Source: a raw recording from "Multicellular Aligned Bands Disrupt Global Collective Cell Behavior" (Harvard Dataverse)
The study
The authors confine primary pig aortic valve interstitial cells to circular collagen islands, nominally 400 µm across, microcontact-printed on ~20 kPa polyacrylamide gels, and image how the cells organise over days in culture. Cell type is inferred from the paper; the files are unlabelled.

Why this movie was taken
It is one of several islands imaged about daily with calcium depleted by 1 mM EDTA from 24 or 48 h after seeding; a separate experiment images untreated islands. EDTA chelates calcium, which cadherin-based cell-cell adhesion needs (general knowledge, not stated in the record). This island is in the 48 h group; EDTA is inferred to be added just after frame 1, making frame 1 the pre-treatment view, and stays to the end. Single panel, 20x phase contrast, grey, no fluorescent marker; 0.70 µm per pixel, field 694 µm. Three frames at one stage position: culture day 2 (0 h), day 3 (23.2 h) and day 4 (46.9 h); day 1 is about 24 h after seeding. Images were binned 2x2, background-flattened and shown at one fixed contrast, but not registered: position, focus and optical contrast vary between visits. Single cells cannot be followed between frames.

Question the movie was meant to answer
Does calcium depletion from 48 h change the shape, arrangement or coverage of cells on the island, and if so, where and by which day?

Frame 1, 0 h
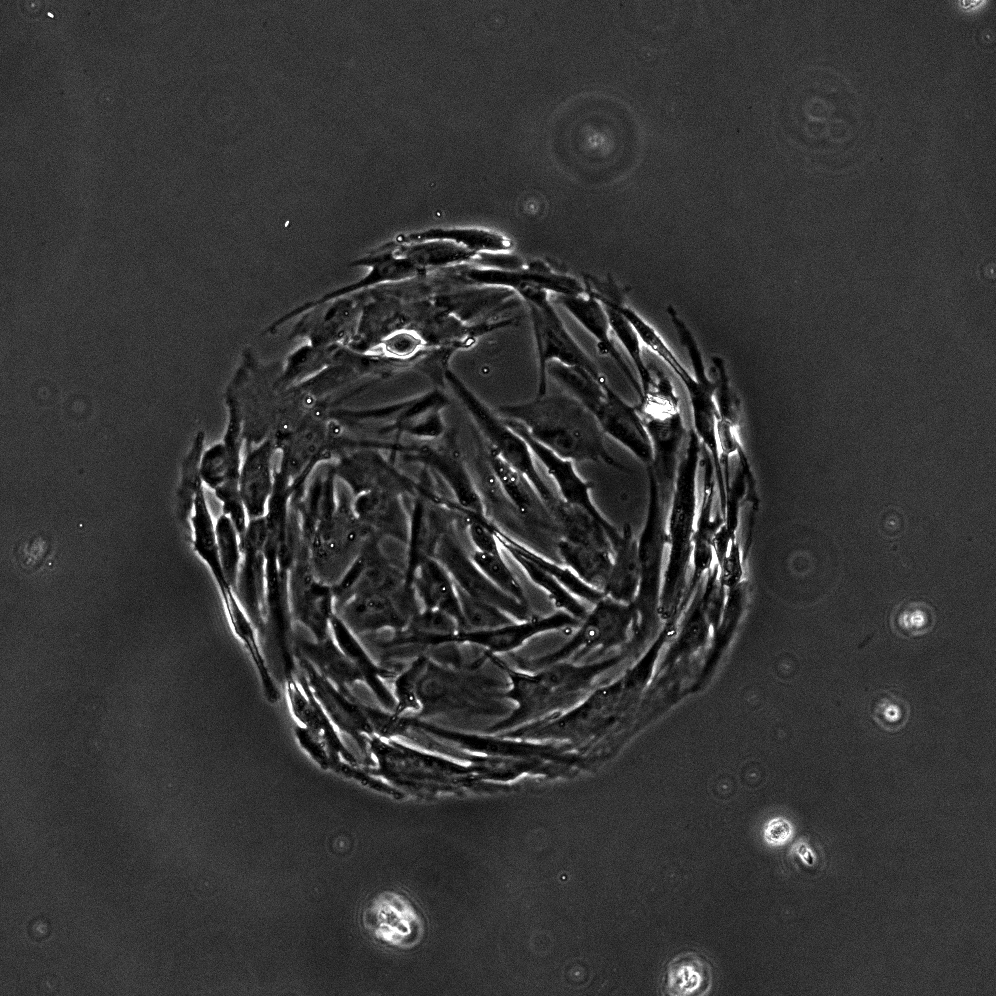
Valvular interstitial cells, the fibroblast-like cells that maintain collagen matrix in the aortic valve, are here held on a disc of collagen. They grip it through integrins, pull on the compliant gel with actomyosin, and stop where the collagen ends because bare polyacrylamide offers little to bind. In other confined fibroblast-like cultures, spindle cells align along such a boundary, and crowding and contact with neighbours pass that alignment inward. Cadherin junctions, which need extracellular calcium, can couple the cells mechanically. EDTA will test whether the arrangement depends on that coupling, though it also binds magnesium, which integrins need, so weakened matrix adhesion is an alternative route to any change.

Before treatment, the cells have already organised the periphery: long, slender cells lie nearly parallel to the edge in a band several cells deep, densest along the sides and bottom. Inside it, cells are broader and more mixed in direction, with a diagonal group through the centre. Coverage is incomplete, with cell-free collagen persisting in the upper and right interior. Most cells are flat and spread; one spindle-shaped cell near the top has a thickened, strongly refractile body, perhaps retracting or preparing to divide. The ring therefore predates calcium depletion, so the test is mainly whether it is maintained and whether the interior fills.

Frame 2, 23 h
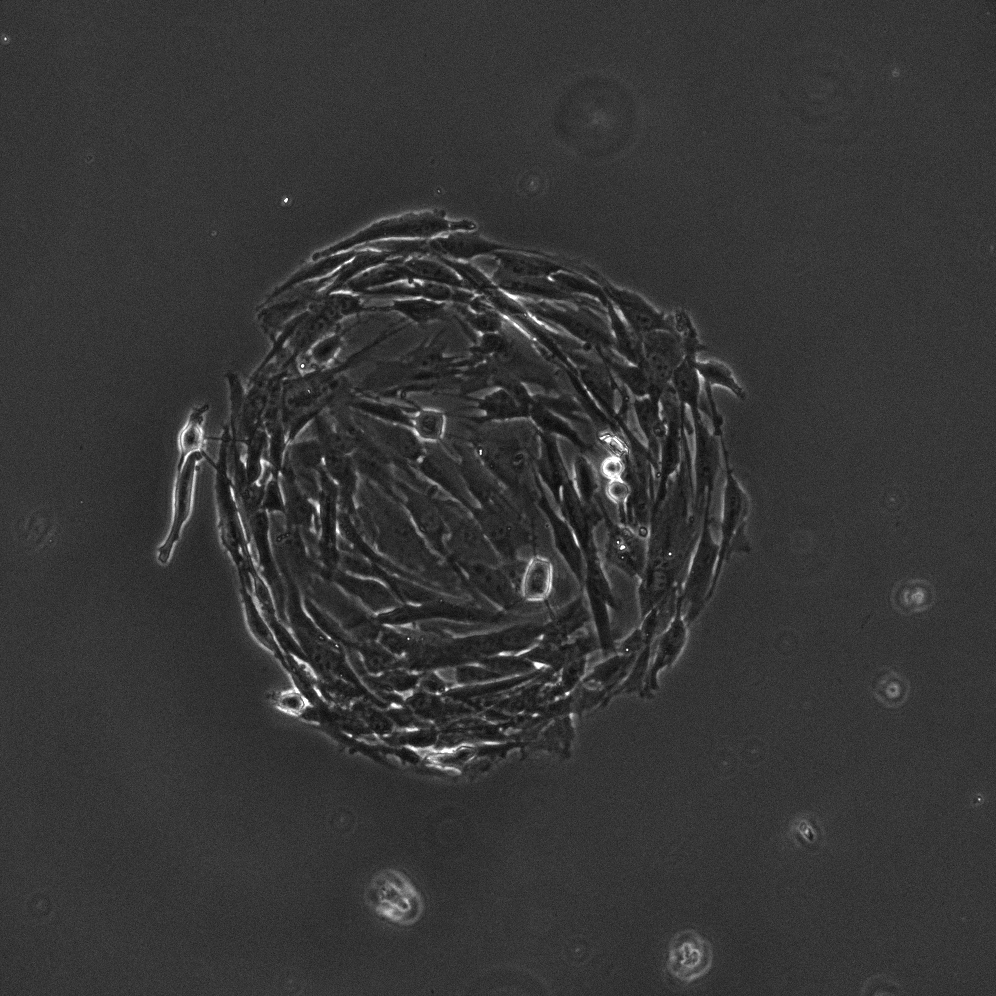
The cells keep their circumferential order through nearly a day in EDTA while filling most of the interior, so calcium depletion has not visibly dismantled the ring. Slender cells now form a denser, more continuous band across the top and upper right, and edge-parallel alignment reaches further inward than before. The large upper and right-hand bare patches are mostly covered, and the central diagonal alignment remains as strong. Migration, spreading and division could each have contributed. Edge guidance and crowding could sustain this order with weakened cadherins: rat fibroblasts on similar discs still aligned along the boundary in another calcium chelator, EGTA (PMC8478414). Junction loss itself is not shown here.

Attachment at the margin looks less secure: cells have drawn inward by roughly 10–20 µm on the left, upper right and lower right, though others filled outward at the upper left, so the footprint is only about 4% smaller. A thick, refractile cell lies beyond the left edge, tethered by thin strands, and another sits at the lower left margin. Reduced integrin grip or contractile pulling may explain this. Two interior cells have compact, angular bodies with fine processes, and two adjoining round cells sit to the right; partial detachment, division or death are all possible. Without an untreated island, none can be assigned to EDTA.

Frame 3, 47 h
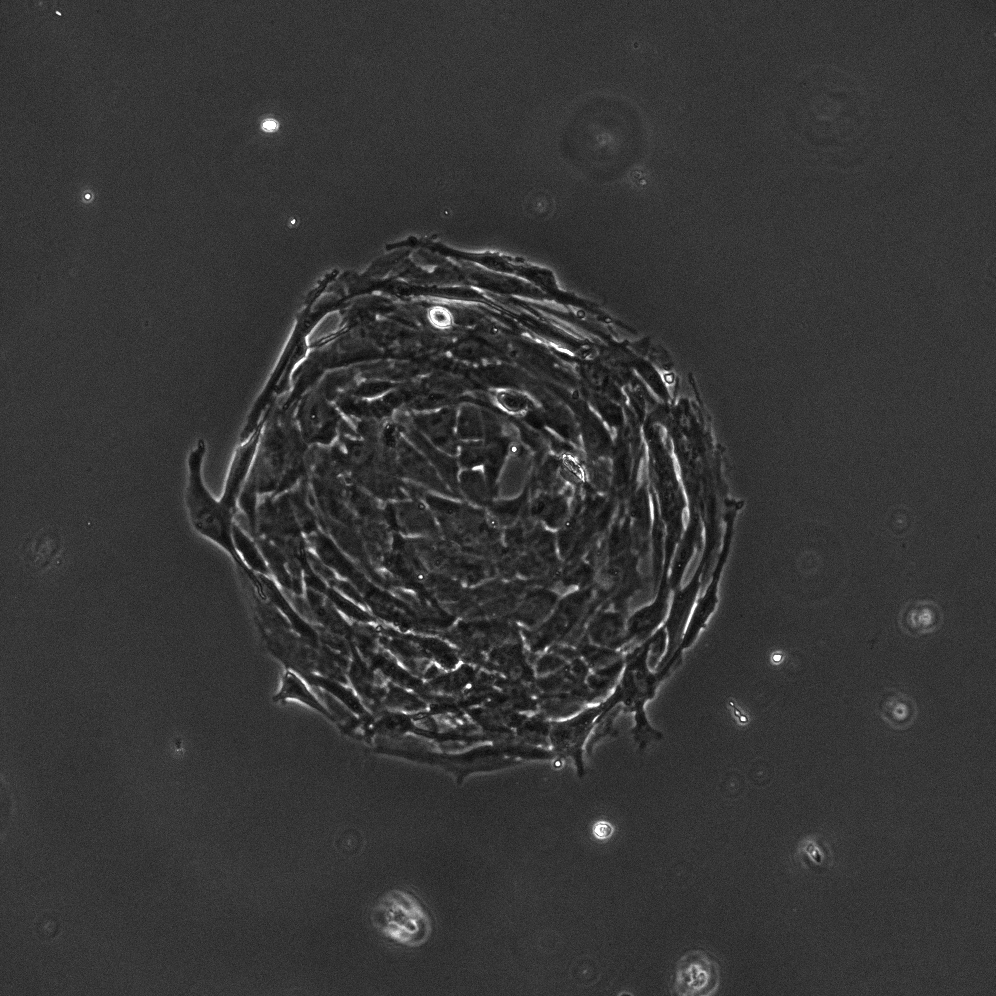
The cells have packed the interior into a nearly continuous layer by the second day in EDTA while the layer itself has drawn in. The central diagonal alignment has largely given way, its order falling by about half, to shorter, broader, partly polygonal cells, with arcs of cells curving around a point above the island's middle. Division, migration and spreading could have supplied the crowding, and the shrinking outline probably added to it; only small gaps remain, in the upper centre and between slender cells near the edge. Long cells still follow the top and right margins, so the ring has outlasted the treatment.

The footprint is 8–9% smaller than a day earlier and about 12% below its starting area, with the newest retreat, roughly 10–20 µm, along the right, upper right and lower edges. At the upper left, edge cells form a taut, straight span, and the outline is more angular, suggesting actomyosin tension between anchored points; spikes at the lower edge may mark remaining anchors. A flat cell bulges beyond the left margin where a refractile one hung before, and no large sheet has peeled away, so the cells have lost ground at the margin without general detachment. Contraction, weaker grip or both could explain that.

Overall, calcium depletion has not visibly blocked filling or abolished edge alignment. Residual calcium may have preserved some cadherin adhesion, or edge guidance and crowding may suffice. Without untreated islands, EDTA's contribution to the interior change and the shrinkage remains unresolved.

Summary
Valvular interstitial cells grip the collagen disc through integrins, pull with actomyosin, and stop where the collagen ends. Edge guidance and crowding probably align them, while cadherins may couple neighbours. By 0 h, before EDTA, slender cells already ringed the island several cells deep around an incompletely covered interior with a diagonal group at its centre. By 23 h the cells had covered most bare patches, thickened the upper ring and extended edge-parallel alignment inward, keeping the diagonal group; the margin had drawn inward in places, and a refractile cell hung tethered beyond the left edge. By 47 h they formed a nearly continuous layer on a footprint about 12% smaller than at the start. Shorter, broader, partly polygonal cells had largely replaced the central diagonal alignment, with arcs curving around a point above the middle, while long cells still followed much of the margin, which had become angular with a straight upper-left span. Migration, spreading and division could all have contributed to filling, and contraction may have helped close the remaining space.

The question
Partly. The cells did change after calcium depletion: coverage rose mainly in the upper and right interior by 23 h, and central cell shape and alignment changed mainly between 23 and 47 h. The footprint fell about 4% by 23 h and about 12% by 47 h. The peripheral ring persisted in all three frames, so the treatment neither abolished edge alignment nor prevented filling here. Three other islands treated at 48 h differ: one keeps its central diagonal and full footprint to day 4, one keeps its outline but has large holes within it, and one collapses, though it had begun losing its edge before EDTA. Two islands treated at 24 h instead end as sparse, separate, slender cells. The interior change here is therefore not a uniform response to EDTA, and earlier treatment may matter more. Whether EDTA caused, slowed or altered any change is not answerable: there is no untreated counterpart, cells cannot be followed, and neither junction loss nor free calcium is shown.

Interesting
1. The centre passes from a strong diagonal group inside a ring (0 and 23 h) to weaker order with off-centre arcs (47 h). In liquid-crystal terms, at 23 h two half-integer orientation defects sit about 190 µm apart at the ends of the diagonal; by 47 h order is too weak to say whether they moved, merged or dissolved. Untreated rat fibroblasts on discs also became compact with time (PMC8478414), so this need not be EDTA. Low confidence from three frames; map orientation on many islands, with frequent imaging, with and without EDTA.

2. The cell-covered footprint is about 12% smaller at 47 h than at 0 h, with 15–25 µm of retreat along the right, upper right, lower and left edges, while the straight span suggests tension. Contraction could be densifying the layer alongside any division; rat fibroblasts that adhere to each other likewise condense on soft substrates (PMC8478414). High confidence in the shrinkage, low in its cause; combine traction microscopy, collagen labelling, nuclear counts and myosin inhibition.

3. Cells reach beyond the margin on the left at 23 and 47 h, and short spikes project at the lower edge by 47 h. They may be using matrix they secreted, or remaining attached only to neighbours; the spikes may also be anchors left as the margin retreats. Low confidence; stain fibronectin, collagen and paxillin, and image live.

